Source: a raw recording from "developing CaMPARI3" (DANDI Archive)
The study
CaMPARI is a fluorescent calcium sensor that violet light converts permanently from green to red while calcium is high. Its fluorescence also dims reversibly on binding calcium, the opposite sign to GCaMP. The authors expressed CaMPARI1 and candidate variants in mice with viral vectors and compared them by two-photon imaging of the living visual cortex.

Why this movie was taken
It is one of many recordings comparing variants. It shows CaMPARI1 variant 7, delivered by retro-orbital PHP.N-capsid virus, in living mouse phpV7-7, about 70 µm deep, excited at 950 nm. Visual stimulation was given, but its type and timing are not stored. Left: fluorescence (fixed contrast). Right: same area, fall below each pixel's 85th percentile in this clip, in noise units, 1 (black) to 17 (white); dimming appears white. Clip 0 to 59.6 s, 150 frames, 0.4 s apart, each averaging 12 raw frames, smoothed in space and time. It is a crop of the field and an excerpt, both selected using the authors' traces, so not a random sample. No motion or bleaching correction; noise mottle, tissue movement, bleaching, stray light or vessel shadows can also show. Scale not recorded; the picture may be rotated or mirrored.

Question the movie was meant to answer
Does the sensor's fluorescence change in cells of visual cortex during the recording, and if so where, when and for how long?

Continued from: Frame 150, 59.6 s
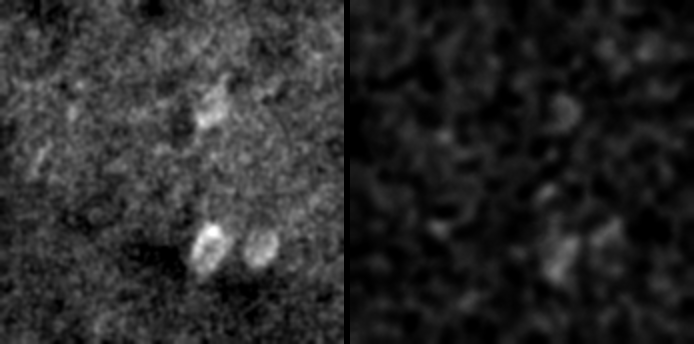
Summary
Cortical cells, probably neurons, express CaMPARI1 variant 7 in the cytoplasm. Spiking opens voltage-gated channels; the calcium that enters binds the sensor and dims it, and fluorescence recovers as pumps and exchangers remove calcium. The cells stayed near rest for about 10 s, then the three brightest lost roughly a tenth of their contrast together, a doubtful start. The larger paired cell dimmed steadily from about 19 s, surged at 30 s, and was lowest near 35 and 38 s. Its smaller neighbour dimmed unsteadily from about 16 s, fell across its whole soma by 35 s and again at 38 s, and was almost at rest by 43.2 s. At 38 s the larger cell had lost about 43% of its starting contrast against the neuropil, the neighbour about 55% and the solitary cell about a third. The larger cell recovered more slowly and was nearly at rest by 49 to 51 s, with its bright rim restored. It dimmed again, slightly, from about 52 to 58.4 s and was recovering at 59.6 s. Repeated spiking probably drove these changes, while focus drifted and the whole field faded slowly.

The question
Yes, in at least two cells with good support. The larger paired cell matches its rest state at 0.0 s, is strongly dimmed at 31.6 and 37.6 s, and is nearly restored at 51.2 s: about 30 s of reversible dimming, followed by a small, uncertain return of about 7 s. The neighbour probably responds from about 34 to 43 s, with weaker, less certain falls between 16 and 33 s. The solitary cell probably responds too, more weakly, over the same 34 to 43 s. The faint fourth cell and the neuropil show no established response. The field as a whole fades by about 5 to 6% over the minute, from bleaching, drift or a tissue-wide change. That cannot produce falls that recover, but it can explain most of what is not recovered. Brief field-wide dips near 35 and 38 s exaggerate the sharpest peaks. Without stimulus timing, a visual cause cannot be assigned.

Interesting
1. The larger cell stays dimmed for about 30 s with repeated partial recoveries. This could mean prolonged firing or slow calcium clearance. Slow unbinding alone is unlikely, since purified CaMPARI1 releases calcium with a time constant of about 3 s (PMC6202339) and the neighbour recovers within one to two seconds. I am fairly sure of the duration but not the cause. Simultaneous electrical recording of spikes, plus variant 7's measured unbinding rate, would separate these.

2. The paired cells are lowest together near 35 and 38 s, but the neighbour recovers first, while fine neuropil contrast hardly changes. They could share input yet differ in firing, calcium buffering or extrusion. I am moderately sure of the shared falls and less sure of shared input, because a field-wide dip coincides with each. Motion-corrected volume imaging over many trials, with paired recordings, would test it.

3. The solitary cell falls in step with the pair at both peaks and stays about a quarter or more below its starting contrast until about 41 s, two to three times the loss in fine neuropil structure. It probably receives the same input more weakly, but a focal shift may contribute. My confidence is moderate to low. A calcium-insensitive second fluorophore in the same cells would reveal focal shifts, and repeats with known stimulus timing would show whether the coincidence recurs.

